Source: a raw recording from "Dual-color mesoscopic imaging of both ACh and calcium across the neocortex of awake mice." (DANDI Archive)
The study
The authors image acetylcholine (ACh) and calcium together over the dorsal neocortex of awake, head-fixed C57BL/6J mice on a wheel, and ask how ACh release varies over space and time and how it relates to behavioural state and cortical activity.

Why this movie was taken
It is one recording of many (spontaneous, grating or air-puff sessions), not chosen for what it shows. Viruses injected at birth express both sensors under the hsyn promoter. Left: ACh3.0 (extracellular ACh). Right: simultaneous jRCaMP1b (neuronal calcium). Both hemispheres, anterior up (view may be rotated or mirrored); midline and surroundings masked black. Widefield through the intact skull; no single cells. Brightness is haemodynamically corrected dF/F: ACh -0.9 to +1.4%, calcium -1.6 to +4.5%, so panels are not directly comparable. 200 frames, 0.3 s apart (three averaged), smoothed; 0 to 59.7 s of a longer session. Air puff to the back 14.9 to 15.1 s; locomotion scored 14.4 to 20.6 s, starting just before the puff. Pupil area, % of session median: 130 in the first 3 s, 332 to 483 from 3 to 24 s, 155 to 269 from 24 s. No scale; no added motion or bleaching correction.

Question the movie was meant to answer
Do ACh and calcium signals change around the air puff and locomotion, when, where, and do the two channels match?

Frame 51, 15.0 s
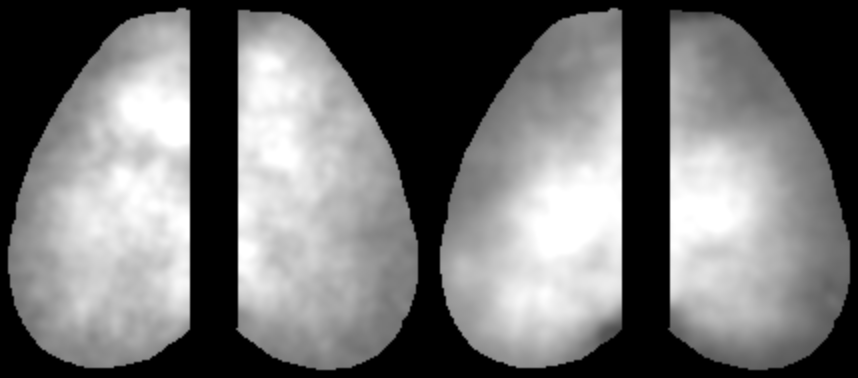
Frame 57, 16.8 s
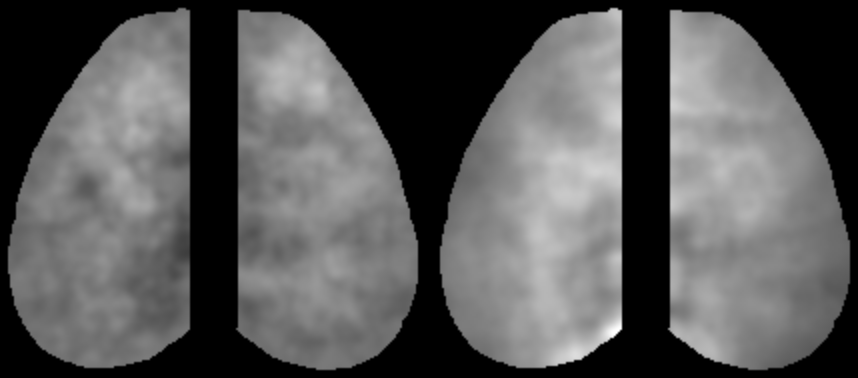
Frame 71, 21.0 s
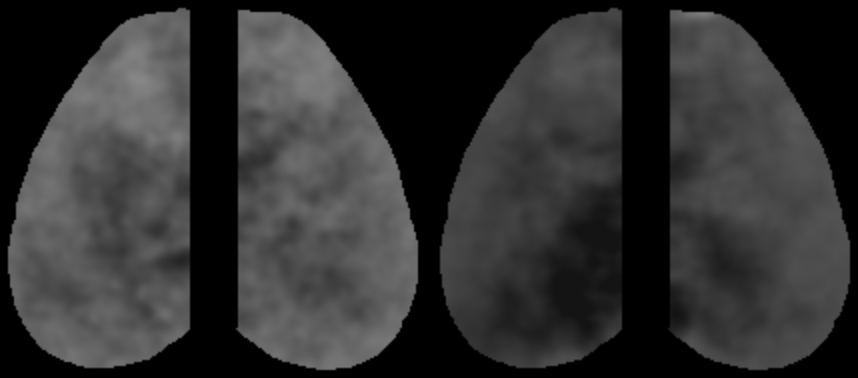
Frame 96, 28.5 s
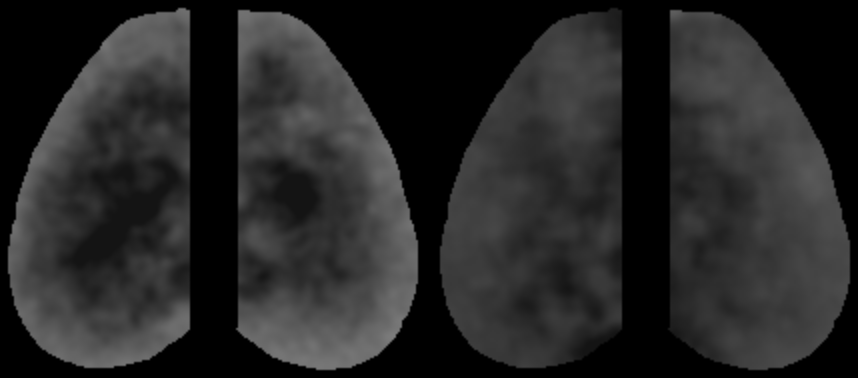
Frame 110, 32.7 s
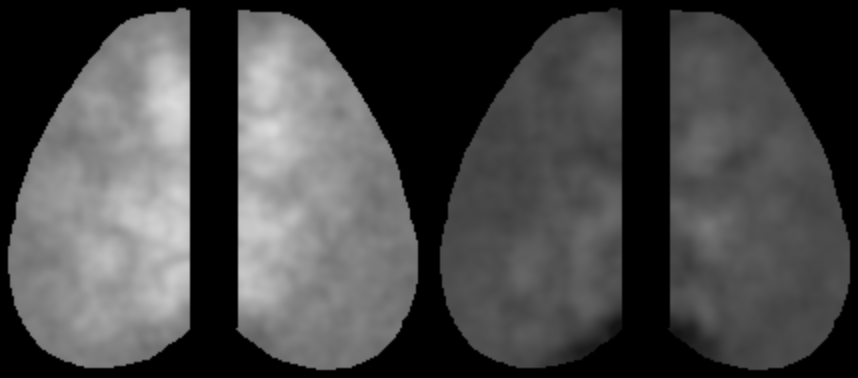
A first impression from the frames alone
Deep, repeated acetylcholine undershoot after running, confined to central cortex. Seen: ACh3.0 reaches the display floor over central cortex at 25.5 s and again at 28.5 to 28.8 s, with roughly mirrored patches and a spared rim. Calcium is relatively high at 25.5 s, so the channels do not match. The notes place dips near 23.4, 25.5, 28.5 and 31.2 s. The site overlaps cortex strongly activated at 15.0 s. Inference: basal forebrain cells supplying this territory may pause repeatedly as arousal wanes, or releasable transmitter may be depleted. Delayed blood volume after running could give a similar map, because residual absorption can differ between the green and red channels.

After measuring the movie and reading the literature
Acetylcholine signal stays low after one run
For about ten seconds after one short run by one mouse, the acetylcholine signal over the middle of the cortex stayed below its resting level, lower than the calcium signal would predict, but none of four other run endings clearly repeated this and blood-flow effects could not be ruled out.

What cannot be settled comes first. The 395-nm control channel is not in these movies, no other run by this mouse was available, and none of four other run offsets (two mice) clearly repeats the finding. The cause is therefore untested, and every claim below concerns one event in one mouse.

What is seen: a mouse is puffed on the back just after it starts to run. Acetylcholine and calcium surge, and fall as the run ends. Central ACh then crosses -0.3% at 21.0 s, averages -0.55% from 22.2 to 31.2 s, and is restored by 32.7 s, against -0.12% in later rest. The fall is bilateral and present for all six baselines tried. It is deeper than low calcium usually brings: with calcium below -0.6, ACh averages -0.56 in the trough and -0.09 elsewhere, and the gap survives tighter matching.

Three parts of the first description need correcting. The dips are one plateau interrupted by small rises, with no more variance than later rest. The trough is not confined: the rim moves with the centre at its usual one-third gain. And calcium at 25.5 s is high only for the trough, not for the clip. I first found frontal cortex relatively spared, suggesting a distinct map. This did not survive: the frontal/parietal falls change from 0.16/0.45 to 0.88/0.73 with the baseline, and similar differences occur elsewhere in the clip and in this mouse's no-run puff clip.

Link to running is weak. Of four other offsets, one gives a weaker dip, one a frontal dip that began during running, two none; AM08 has similar relative troughs with no run. Surrogates with the clip's own spectrum reach this depth in 21%. Depletion and repeated pausing lack support: strong bursts return. The pupil does not explain it, since ACh is normal later at similar size.

I lean to a brief quiescent state with low cholinergic tone (about 50%, inferred), because calcium moves with it and the ending takes about a second. Residual blood-volume signal remains serious (about 38%): the map resembles the calcium activation map more than the ACh one, and GFP alone responds at locomotion. The 6-12 s delay it needs argues against it, weakly.

The source paper could not be opened. The nearest paper opened, PMC5105162, describes a slow decay of cholinergic axon activity with the pupil at run offset, with no below-rest trough in the passages read. What is left as new is small: a single unexplained event, checkable in the deposited control channel across all run offsets.

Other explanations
(a) Residual haemodynamics after imperfect 395-nm correction, about 38%, NOT excluded. For: trough map resembles the calcium activation map; calcium shows a partly similar central fall (r=0.54); the two colours are absorbed differently, so unequal depth is expected; GFP alone gives locomotion responses in widefield (PMC12119086). Against: the residual anticorrelates with past calcium only for a kernel peaking at 6-12 s (r=-0.38 to -0.56), not 1-4 s (+0.28 to -0.13) (one event, kernels scanned); quick ending. Uninformative: high-pass inter-channel map correlation in windows overlapping the trough (0.31, 0.28) lies within that of other windows (0.05-0.63). (b) Repeated basal forebrain pauses, about 3%: no excess variance over later rest; basal forebrain not recorded. (c) Transmitter depletion, about 3%: a burst reaches +0.60 at 32.7 s and about +1.2 at 52.8 s, and AM08 has similar troughs with no run. (d) Drift or a chance low epoch, about 6%: surrogate P=0.21 with the clip's own spectrum; drift would not reverse in about 1 s. Display clipping and duplicated frames: excluded.

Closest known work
Nearest: PMC5105162 (Reimer 2016; opened, passages): cholinergic axon activity decays slowly with the pupil after locomotion offset. Same: behaviour at run offset. Different: axonal calcium, V1/A1 only, no fall below rest in the passages read; here ACh is low while the pupil is still large. PMC10238096 (Collins 2023; opened, passages): cholinergic axons across dorsal cortex fall over 1-2 s as facial movement ends; no undershoot in passages read. PMC12119086 (opened): GFP alone shows locomotion-onset responses, and two-photon GRAB-ACh3.0 locomotion responses are judged a mixture; supports the main rival. PMC11177117 (opened, passages): widefield GRAB-ACh3.0, jRGECO1a and haemoglobin; air-puff haemodynamics with a broad peak and undershoot. PMC13251989 (opened): passages returned were methods only. PMC11281783 (abstract only). Left as new: one ~10-s below-rest ACh signal, deeper than calcium predicts, in one clip.

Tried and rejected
Could the processing have made it? Three-frame averaging, smoothing and the median filter cannot create a 10-s fall. Display clipping and duplicated frames are excluded. A 60-s excerpt can: 'below rest' depends on the baseline available (depth -0.43 to -0.83 over six baselines), and one excerpt cannot show rarity. The authors' dF/F baseline and regression correction come before these movies and are untested; no bleaching or motion correction was added. Rejected by my own tests: the frontal/parietal dissociation (baseline-dependent, reversed for one baseline, and equalled elsewhere); an earlier circular version of it (ROIs taken from the maps compared; redone); calcium as sole driver; fast hyperaemia kernel (poor match, one event); pupil as sole driver. Uninformative: vessel imprint by high-pass correlation; map correlations of selected low epochs across movies (0.56-0.68), which any central map would give.

